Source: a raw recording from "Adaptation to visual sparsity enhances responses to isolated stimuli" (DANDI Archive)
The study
The authors use two-photon imaging of genetically targeted optic-lobe neurons in living, head-fixed fruit flies viewing light and dark patterns. They ask whether and how motion-vision neurons adapt to stimulus sparsity, that is, whether contrast changes are rare and isolated or dense.

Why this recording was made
It is one of many, covering ON- and OFF-pathway cells and direction-selective T4/T5 cells. Here Mi1 neurons (ON-pathway medulla cells) express GCaMP6f (brighter = more calcium) in a female, 2-7 days old (listed genotype +;UASGC6f;R19F01). One optic-lobe plane. Top: fluorescence, fixed contrast. Bottom: change from each pixel's clip median (grey none, white brighter, black dimmer). First minute of a 6 min recording: 195 frames, 0 to 59.69 s, each averaging 4 raw frames, about 0.31 s apart at the stated 13 frames/s (the file also lists a conflicting rate of 3). Background subtracted and smoothed; motion and bleaching not corrected by the movie's makers. Speckle is photon noise; paired black and white edges may be tissue motion, faint stripes stray stimulus light. Stimulus identity and times, and scale, are not recorded. The picture may be rotated or mirrored. It was not chosen for what it shows and may be uneventful.
Question for this movie: does Mi1 calcium signal change during this minute, and if so where, when and in which direction?

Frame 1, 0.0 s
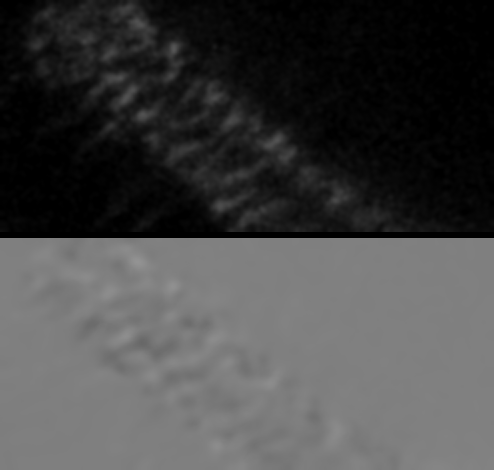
Mi1 neurons carry light increments from the lamina to the motion detectors of the fly's ON pathway. Known anatomy places one Mi1 in each medulla column, so neighbouring cells sample neighbouring points of visual space. Its arbors in layers M1 and M5 collect input, much of it from L1, and its cholinergic terminals in M9-M10 contact T4 dendrites. Brightening reduces L1's glutamate release, which relieves inhibition of Mi1, so Mi1 depolarises and calcium enters. GCaMP6f reports that calcium with a lag, and the experiment asks whether the response rescales when contrast changes are rare or dense.

Here the Mi1 array crosses the plane as an oblique band, with thin parallel neurites linking brighter swellings along both margins, as expected of columnar axons joining layered arbors. Faint fibres leaving one margin are probably cell-body fibres, which would make that side distal, but the orientation is not recorded.

The cells sit at modest, uneven baseline fluorescence, which reflects GCaMP amount and focus as well as calcium. No column or layer stands out as active: the difference from the median is a mosaic of small adjacent gains and losses within the band, more consistent with slightly displaced tissue than with a shared calcium rise.

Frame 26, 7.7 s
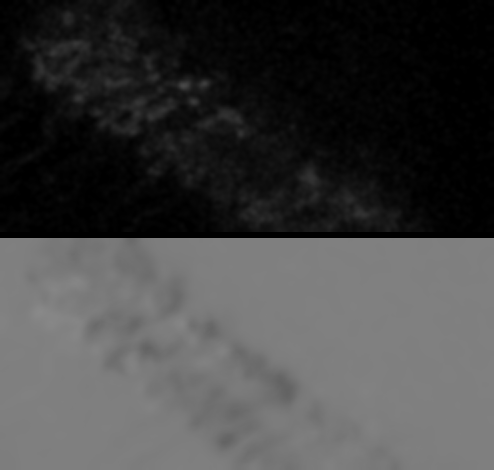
The Mi1 population goes through calcium rises shared across columns, at about 0.3, 4.3-4.6 and 6.5 s, and by 7.7 s has come back down. At 0.3 s the whole array nearly doubles and fades by about 1 s. The neurons then stay dim until 4.0 s, more than double within one frame at 4.3 s, fade by 5.5 s and brighten again at 6.2-6.5 s in both arbor margins, the linking axons and the probable cell-body fibres. By 7.7 s most of the array is at about half to three quarters of its median. Such synchrony fits a widespread light increment depolarising many columns together. The dark surroundings brighten in step at 4.0-4.9 and 6.2-7.1 s, as stray screen light would.

Tissue movement complicates this reading. The focal plane shifts repeatedly, most clearly around 0-4 s and 5.5-6.2 s, when different fibres and arbors come into view, so the sizes of these first rises are uncertain. Focus alone explains them poorly: the arbors seen at 4.0 and 4.3 s are largely the same, as are those at 5.8 and 6.2 s, yet the later frame of each pair is about two to three times brighter.

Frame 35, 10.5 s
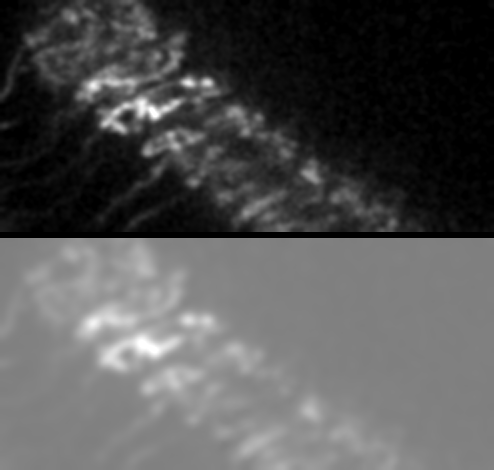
The Mi1 population repeats its shared calcium rise twice here, driven by what is very probably a full-field light flash. The neurons are dim at 8.0 s, bright by 8.3-8.6 s, mostly faded by 9.2 s and at or below their median at 9.5-9.8 s, then bright again at 10.5 s. With 4.5 and 6.5 s, that makes four peaks 2 s apart. The surroundings brighten from about 8.0 to 8.9 s and again from about 10.2 s, as stray light from a screen switching on for one second in every two would. In a Tm1 (OFF-pathway) recording from another fly of this study the same light steps recur, and calcium peaks about a second later, after the light goes off; that is what opposite contrast preferences predict.

The main rise takes about one frame (0.3 s). The fall has begun by 8.9 s while the stray light is still on, so calcium probably declines even before the light ends.

Focus cannot account for it: the same arbor outlines are present but dim at 8.0 s and bright at 8.3 s. The same few columns gain most at both peaks, with axons and probable cell-body fibres joining in. At 9.2 s they remain above median while the sparser half is below, which may reflect response size, expression or focus.

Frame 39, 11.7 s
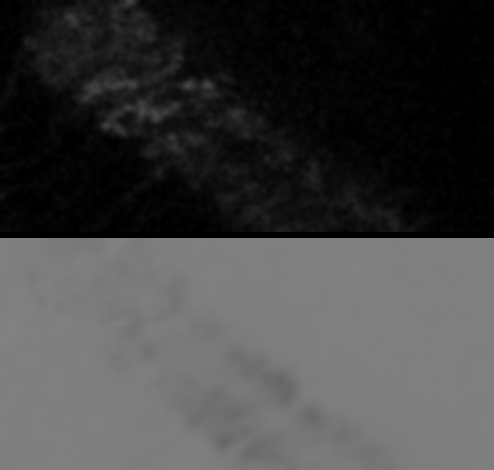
The Mi1 population is now coming down from its fourth shared calcium rise since 4 s, with no new rise yet. Arbors, linking axons and probable cell-body fibres all fade steadily from 10.5 to 11.7 s, and the strongest columns lose roughly half their brightness by about 11.1 s. The fall starts by 10.8 s, while stray light in the surroundings suggests the screen is still bright; that light drops between 11.1 and 11.4 s. A transient response would do this: in other flies Mi1 calcium peaks at light onset and decays to a plateau within about 2 s of steady light (PMC6845231). Calcium clearance and GCaMP6f unbinding then shape the rest of the decay. The arbors keep their outlines while dimming through 11.4 s, so a focal shift is not the main cause.

The sparser half reaches its median by 10.8-11.1 s and then drops below it, whereas the strongest columns stay above until about 11.4 s. Starting from a smaller peak could explain that order without faster clearance. By 11.7 s most of the array is below median. The light decrement probably contributes, since darkening restores L1's glutamate release; glutamate-gated chloride channels in the visual circuit are needed for Mi1's ON response, but removing them from Mi1 alone spares it, so parallel and GABAergic routes share the work (PMC6845231).

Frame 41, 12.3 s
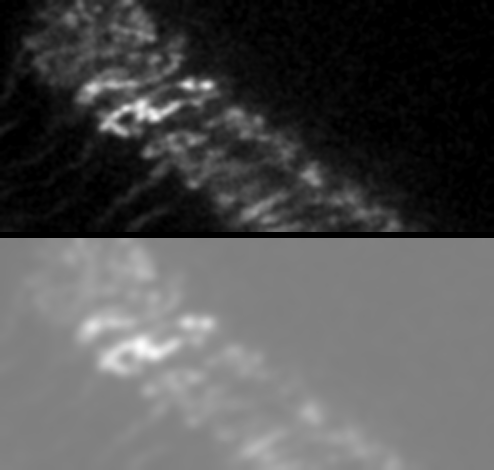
The Mi1 population enters another shared calcium rise, about 1.8 s after the 10.5 s peak and the fifth in a 2 s series since 4.5 s, as expected if the same light flash returns. The cells lift only slightly at 12.0 s, mainly in the usual strongest columns and one axon in the sparser half, then surge within one frame. The surroundings are also only partly brightened at 12.0 s and fully by 12.3 s, so the light probably came on late in that 0.3 s window; the faint first step does not show some columns leading others.

By 12.3 s both arbor margins, the linking axons and the probable cell-body fibres are brighter. Mi1 neurons are thought to signal mostly with graded potentials, so depolarisation could spread passively along these neurites and open calcium channels in several compartments. The arbors keep their positions from 12.0 to 12.3 s while brightening about two- to threefold, so refocusing contributes little. Whether 12.3 s is the peak is not yet clear.

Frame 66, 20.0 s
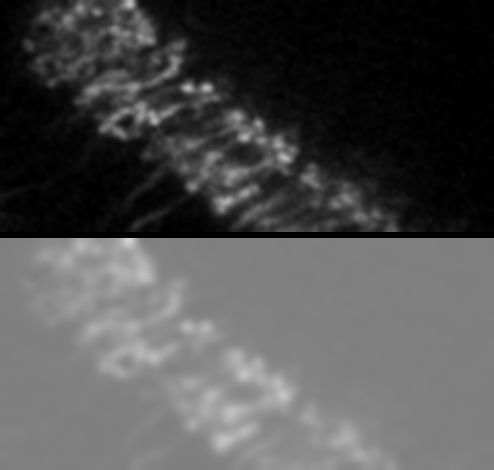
The Mi1 population gives two more flash responses, then leaves this rhythm for a slow, lasting calcium rise. Shared peaks come at 12.3-12.6, 14.5 and 16.3-16.6 s, each with stray light in the surroundings and with a trough between, so the 2 s series holds. The peaks since 8.3 s are nearly equal, so these closely spaced flashes cause no visible decline. After about 17 s the surroundings stay at a steady, intermediate level and no peak follows at 18.5 s. Instead calcium climbs over about two seconds, from 18.2 to 20.3 s, first in the columns toward the end where the array leaves the field, last in the mesh of arbors at the opposite end.

This climb is far slower than the one-frame rise at each flash, so the drive itself probably grows gradually or spreads across the columns. The previously strongest looped columns reach only about two thirds of their flash response at 20.0 s, while the middle columns now exceed theirs in both arbor margins. The visual pattern therefore probably changed, not only its timing. Outlines stay stable apart from a small sideways shift, so focus contributes little.

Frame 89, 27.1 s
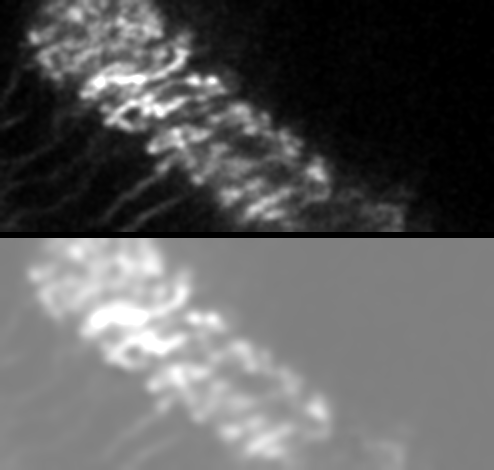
The Mi1 population switches from a sustained calcium level to a stronger rise that passes from column to column. From 20.3 to about 25 s the middle and end columns hold at roughly two and a half times their median, while the mesh and looped columns sag slowly by about a third and then recover. Calcium left over from one flash fades within about a second, so a five-second hold needs continuing drive. In the Tm1 (OFF-pathway) recording from another fly, calcium is low at this same time, as expected if this part of the scene is brighter.

The mesh, at one end of the array, brightens strongly at 25.5-25.8 s, with a smaller early rise in the loops. The mesh and loops peak at about 26.8 s, and by 27.1 s the middle columns have risen in both margins while the far end is still low. Because Mi1 columns map visual space, a light edge or bar crossing the eye would produce this order. The middle columns fall by about a quarter, and the end columns by about a third, just before the front reaches them; darkness or surround inhibition ahead of a moving feature could explain that.

The arbors hold their shapes throughout, so calcium, not focus, explains the sequence.

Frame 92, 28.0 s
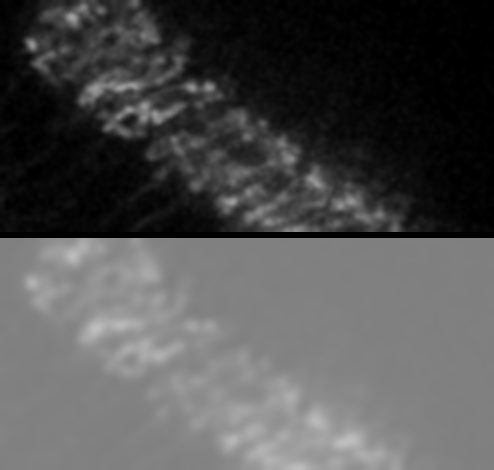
The Mi1 response completes its passage along the array: the end columns brighten last while the others fade. The middle columns peak at 27.1-27.4 s and the end columns between 27.4 and 28.0 s, roughly doubling from their low point. With the mesh and loops strongest at 26.8 s, the rise has crossed the array in neighbour order in about a second, as a light edge or bar crossing the eye would make it do by depolarising one column after another.

The first-responding columns lose half or more of their fluorescence by 28.0 s in steady steps. This matches the decay after earlier responses, so calcium is probably being cleared once the feature has passed. Most arbors still sit above their median, so the decay is incomplete. The probable cell-body fibres nearly vanish, following the columns they adjoin.

The end columns keep much the same outlines as they brighten, so their late gain is mainly calcium and their earlier low was probably a real dip ahead of the front. A small sideways shift adds only fine detail.

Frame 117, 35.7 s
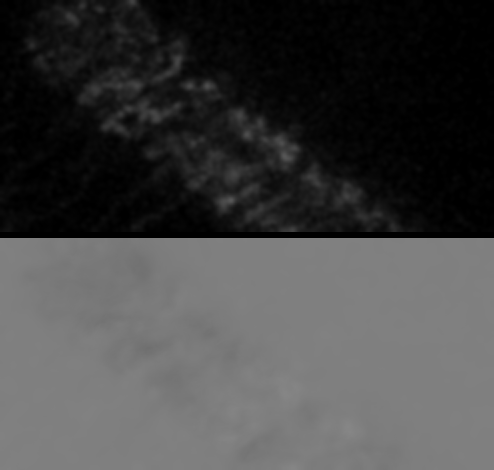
The Mi1 population first completes its calcium decay, then shows weak local responses confined to a few columns. By 29.2 s nearly the whole array has fallen to about its median or below, with only the extreme end slightly above, consistent with calcium clearance after the drive ends.

At 30.2-31.1 s the middle columns recover in both arbor margins while others stay low, and by 32.0 s most cells are close to median. From 32.6 s a narrow group just beyond the middle brightens by up to about half, strongest at 32.6-32.9 s, again in both margins along the axon direction, as expected if individual columnar neurons depolarise throughout their arbors. The gain persists, weaker, at 33.2-34.5 s and is nearly gone by 35.7 s.

Those arbors hold their outlines from 32.0 to 33.2 s, so focus is a poor explanation. A small bright spot or passing edge could drive so few columns. The looped and middle columns beside the group dim by about a quarter to a third as it brightens. Surround inhibition or a darker flank in the stimulus could cause this.

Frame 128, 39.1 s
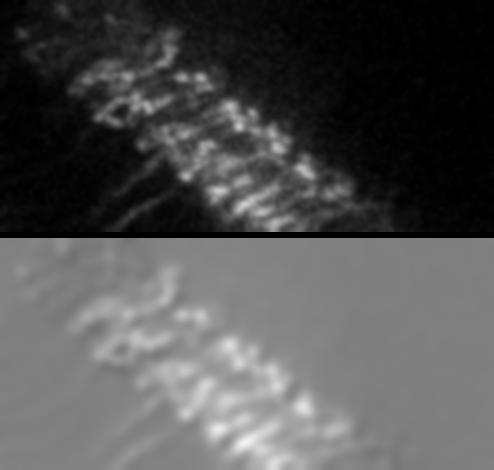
The Mi1 columns now respond in separate groups at different times, showing that calcium can rise in some columns while others stay quiet. Columns at the end where the array leaves the field lift faintly at 36.3 s and clearly by 36.6 s, followed by their neighbours toward the middle at 37.2-37.8 s. The looped arbors beyond the middle then peak at 38.5 s, while the middle columns between these groups stay only slightly raised. At 38.8-39.1 s the middle columns brighten in both margins, just after their neighbours on the end side brighten a second time and while the loops are past their first peak.

Light increments reaching different points of visual space at different moments would depolarise Mi1 column by column. The early groups at 36.6-38.5 s skip the middle, so one smooth edge does not explain them; several patches or a complex pattern fit better. The advance at 38.8-39.1 s follows neighbouring columns, as a moving edge would make it do.

The arbors keep their outlines as they brighten, arguing for calcium. The tissue has shifted sideways by 39.1 s, but the same arbors remain in focus, and the probable cell-body fibres brighten along with the middle columns they join.

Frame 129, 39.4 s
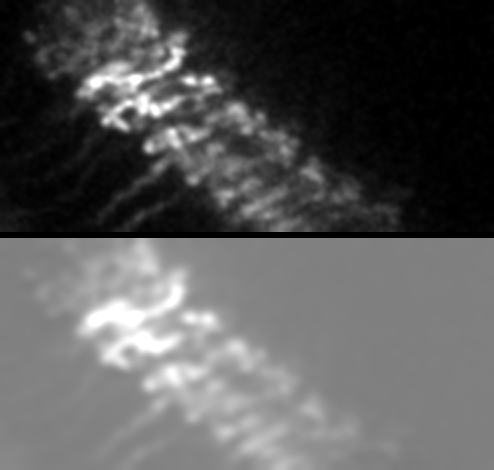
The Mi1 columns with looped arbors undergo a second calcium surge, while columns between the middle and the array's end are already fading. The looped arbors at least double in brightness within one frame, in both margins. The mesh of arbors beyond them also rises, and the middle columns next to the loops gain further, along with a probable cell-body fibre. A light increment reaching this part of visual space would depolarise these cells as the drive to the columns behind them ends or weakens. Coming under a second after their 38.5 s peak, the surge suggests that the same columns were driven again before fully recovering.

The whole array has shifted sideways slightly, but the arbors keep their shape as they brighten, so calcium is the better explanation. The fading columns lose about a fifth to a quarter of their signal in 0.3 s, in line with decays after earlier responses, so calcium clearance after a front has moved on is enough to explain the drop.

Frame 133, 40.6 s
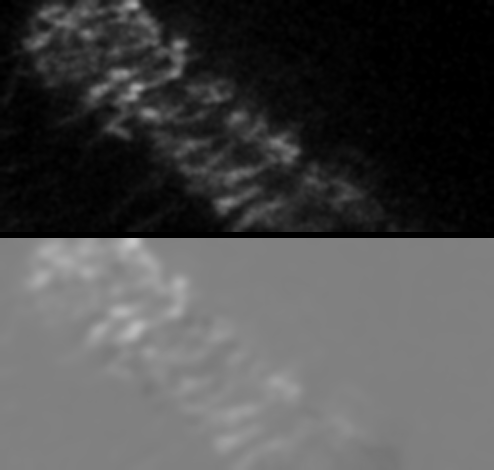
The Mi1 response moves on from the looped columns to the mesh of arbors beyond them, and then calcium falls across the array. At 39.7 s the mesh brightens strongly while the loops hold near their peak and the middle columns fade; the outermost mesh peaks at 39.7-40.0 s. The loops and mesh keep their positions in these frames, so calcium explains the rise. The order since 38.8 s, end side of the middle, then middle, loops and mesh, follows neighbouring columns frame by frame, as a light edge or bar crossing the eye would produce. The middle columns' fading fits the drive moving on, without invoking surround inhibition.

From 40.0 s the loops dim clearly and the mesh follows, consistent with calcium clearance once the increment has passed and inhibition returns. By 40.6 s both remain above median, with the middle closer to it. The loops change shape at 40.3 s, so defocus probably exaggerates the later fall, and the small gains in some middle arbors may be focal too.

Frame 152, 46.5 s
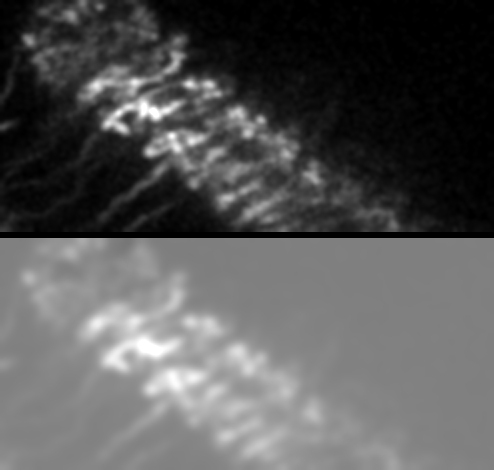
The Mi1 columns first return to low calcium, then give a strong response that passes along the array. By 42.5 s nearly all cells are below their median, consistent with continued calcium clearance, but the arbors also blur, so defocus deepens that trough. Arbors regain crisp outlines near median by 43.7 s and change little through 44.9 s.

Columns toward the end where the array leaves the field begin to rise at 45.2 s and reach three to four times their median in both margins at 45.5-45.8 s, while the middle columns stay low. The middle columns rise at 46.2 s. By 46.5 s the first columns have faded partly, and the middle and nearest looped columns are the brightest, with the mesh only modestly raised. Probable cell-body fibres brighten along with the columns nearest them, suggesting they belong to these neurons.

Loops and puncta keep their shapes from 44.6 to 46.5 s, so calcium explains the change well. The front advances to neighbouring columns from frame to frame, in the same direction as at 38.8-40.0 s, so a light edge or bar crossing visual space is the best explanation.

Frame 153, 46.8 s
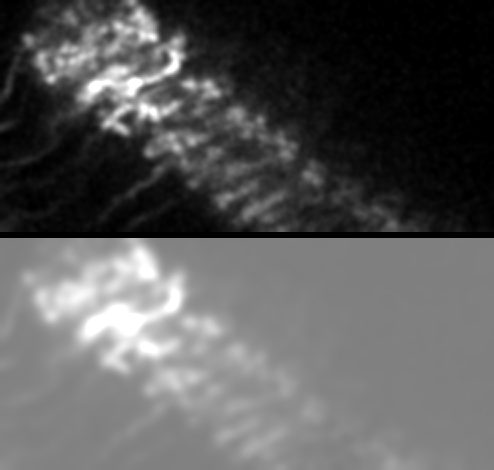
The Mi1 response moves on to the last columns in view: the mesh and the adjoining looped arbors surge within one frame, while the middle columns and the loop nearest them fade. With the end columns bright at 45.5 s and the middle and loops at 46.5 s, the calcium rise has now passed along the array in neighbour order. A light edge crossing the eye would do this by relieving L1 inhibition one column after another. Similar orders at 36.9-39.7 s make such an edge the leading explanation, though the stimulus remains unknown.

The mesh roughly doubles in both margins while the loops and puncta hold position, so calcium explains the rise better than focus. Behind it, the middle columns dim but stay above median, consistent with calcium clearance and GCaMP6f unbinding lagging the end of the drive. The probable cell-body fibres joining the middle fade too, while one nearer the loops brightens slightly, supporting the idea that each belongs to its adjacent columns.

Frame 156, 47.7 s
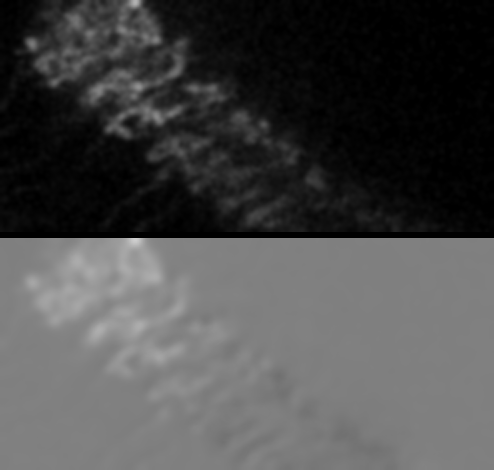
The Mi1 response completes its passage along the array, then calcium falls in every column. At 47.1 s the far part of the mesh still brightens, including one arbor where the array leaves the field, while the adjoining loops are already dimming. The mesh therefore peaks after the loops, extending the neighbour-to-neighbour order seen since 45.2 s, in which the rise crosses the array in about a second and a half. This fits a light edge or bar leaving the visual field sampled here.

From 47.4 s the mesh fades too. By 47.7 s the loops have lost more than half their 46.8 s brightness, yet they and the mesh remain above median, the middle is close to it and the first-responding end columns are well below, at about half to two thirds of theirs. Recovery thus follows activation order, as expected if each column starts clearing calcium when its own drive ends, probably as inhibition returns. The loops keep their outlines, so defocus is a minor factor. The probable cell-body fibres fade with their columns.

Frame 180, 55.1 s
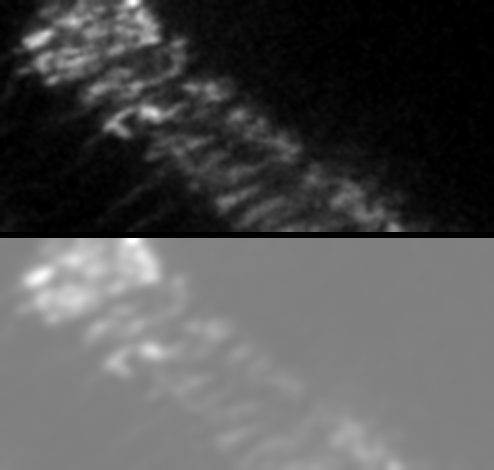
The Mi1 columns finish clearing calcium, rise modestly across the array, then begin a strong response at the mesh. By 48.9 s nearly every cell is below its median, as expected once inhibition returns. The loops and middle stay low through 50.2 s, while the end columns that responded first last time recover slightly.

From 50.5 s the loops and middle sit near median. By 52.6 s the middle and neighbouring columns have slipped by about a third while the loop nearest the middle and its partner arbors in the opposite margin hold at or just above median. This contrast comes mostly from the neighbours' fall, so it is at most a very small local response.

At 53.8-54.5 s calcium rises together in nearly all columns, to about one and a half times median or a little more. At 54.8 s the mesh pulls ahead, and by 55.1 s it has reached four to five times its median, while the loops and middle are already slipping back. The end columns are also up, to about two and a half times. Strength at opposite ends does not fit one edge alone; a widespread increment followed by something starting at the mesh end fits better. The arbors change little from 54.8 to 55.1 s, so the mesh gain is mainly calcium.

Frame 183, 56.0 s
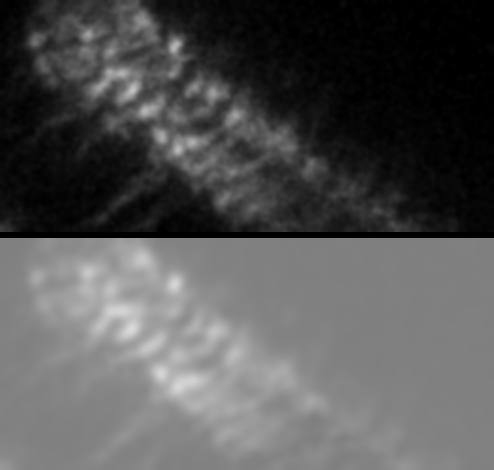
The Mi1 response now passes along the array in the opposite order to the 45.2-47.1 s passage and the same order as at 25.8-28.0 s: mesh first, then loops, then middle columns. At 55.4 s the mesh brightens further, most strongly on the side next to the loops. At 55.7 s the loops surge in both margins, nearby probable cell-body fibres light up, and the adjoining middle columns begin to rise while the outer mesh fades. By 56.0 s the mesh and loops have dropped sharply, whereas columns farther into the middle are brighter.

A light edge or bar crossing the eye in the reverse direction would depolarise the columns in this order. The brightness at the far end of the array at 55.1 s fades as the front approaches, so it belongs to something else, perhaps the shared rise just before.

Arbors change throughout the array between 55.1 and 55.4 s, so the focal plane jumped and sizes across that step are uncertain. From 55.4 to 55.7 s the plane holds while the loops and middle columns brighten severalfold or less and the mesh falls, which supports calcium. Blur at 56.0 s probably exaggerates the fall.

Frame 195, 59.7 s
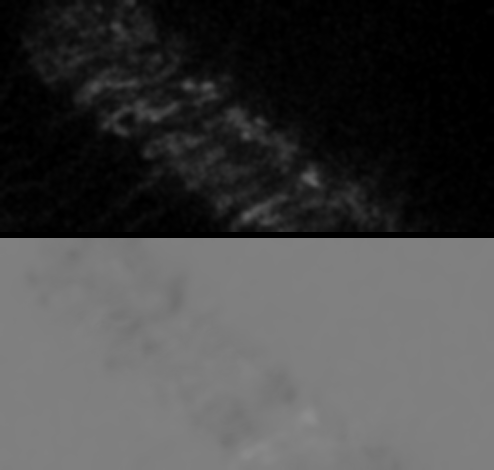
The Mi1 response reaches the columns between the middle and the array's end last, then calcium falls throughout. At 56.3 s those columns are at their brightest, in arbors and a linking axon, and by 56.6 s they too are fading, while the mesh, loops and middle fade but stay above median. This extends the reverse order seen since 55.1 s and fits a light edge or bar crossing the eye the opposite way. The extreme end shows little fresh rise, so the front is not seen to finish; arbors and probable cell-body fibres change there, and the focal plane is unsteady.

By 57.2 s nearly all cells are near or below median, consistent with calcium clearance as inhibition returns, though blur exaggerates the drop. Outlines recover by 58.5 s with the cells still dim, so low calcium persists. A slight lift in middle and loop arbors at 59.1 s is gone by 59.7 s and is too small to call a response.

Over this minute, Mi1 calcium repeatedly rises and falls, sometimes together, sometimes column by column in either direction. The repeated flash responses did not visibly shrink, but without sparse and dense stimuli to compare, adaptation to sparsity cannot be judged.

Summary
Mi1 neurons, roughly one per medulla column, carry light increments to T4 motion detectors. Brightening is known to reduce L1's glutamate release; Mi1 then depolarises and calcium enters, through inhibition that is lifted by glutamatergic and GABAergic routes together (PMC6845231). GCaMP6f reports this with a lag. Here, after a brief rise at 0.3 s and about three dim seconds, calcium rose across the whole array every 2 s, at about 4.5, 6.5, 8.5, 10.5, 12.5, 14.5 and 16.5 s, falling over about a second each time. Stray light in the surroundings came on for about one second with each rise, so full-field flashes very probably drove them. From 18.2 s calcium climbed slowly to a level held from 20.3 to about 25 s.

Responses then became column by column. Calcium passed from mesh to end columns at 25.8-28.0 s, from end to mesh at 38.8-40.0 s and 45.2-47.1 s, and from mesh toward the end at 55.1-56.3 s. Smaller, separate rises came at 32.6-34.5 s (a narrow group) and 36.6-38.5 s (end columns, then loops). Light edges or bars crossing the eye in opposite directions probably explain the passages. As each drive ended, calcium fell column by column, and it was low throughout by 59.7 s.

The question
Yes: Mi1 calcium changes repeatedly, and the movie shows this clearly. The main responses are increases above a low resting level, in both arbor margins, linking axons and often probable cell-body fibres. They are shared at 4.5-16.5 s, with the looped columns strongest, sustained at 20-25 s, and sequential along the array in the four passages, where calcium reaches about three to six times its median. Arbors that keep their outlines while brightening support calcium over focus; the main exceptions are before 8 s and at 55.4-57.5 s, when the plane moves. Falls mostly return cells to rest. Dips of about a quarter to a third just ahead of the 27 s passage, and beside the narrow group at 32.9 s, are real changes in signal, but decreases below rest remain unproven because the median includes responses. A Tm1 (OFF-pathway) recording from another fly has the same light steps, with calcium peaks a second later, and passages at nearly the same four times. That ties these events to the stimulus. The stimulus pattern itself is not recorded, and adaptation to sparsity remains unanswered.

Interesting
Activation crosses the array in about 1 to 1.6 s, twice in each direction, though the last passage is not seen to reach the extreme end. Mi1 is not known to be direction-selective, so the order probably reflects stimulus position. I am confident of the orders and of travel in neighbour order, less of the stimulus shape. Mapping each column's receptive field and aligning responses to logged edges would test it.

Each flash response starts to fall while the stray light is still on, yet at 20-25 s calcium holds for five seconds. In other flies Mi1 calcium peaks at light onset and then settles to a plateau during a 5 s flash (PMC6845231), so a transient and a sustained component could both be at work. Confidence is moderate: focus was stable, but the light at that time is not recorded. The flash peaks from 8.5 to 16.5 s do not shrink, so no adaptation is visible over these repeats. Light steps of varied duration and spacing, plus voltage imaging, would separate sustained drive from slow clearance.

Both arbor margins and nearby cell-body fibres brighten together, suggesting depolarisation spreads through each neuron. I am fairly confident about the margins, and about fibres following their neighbouring columns, less about which cell each fibre serves. Sparse labelling with faster multi-compartment imaging could test spread and reveal differences between input and output arbors.

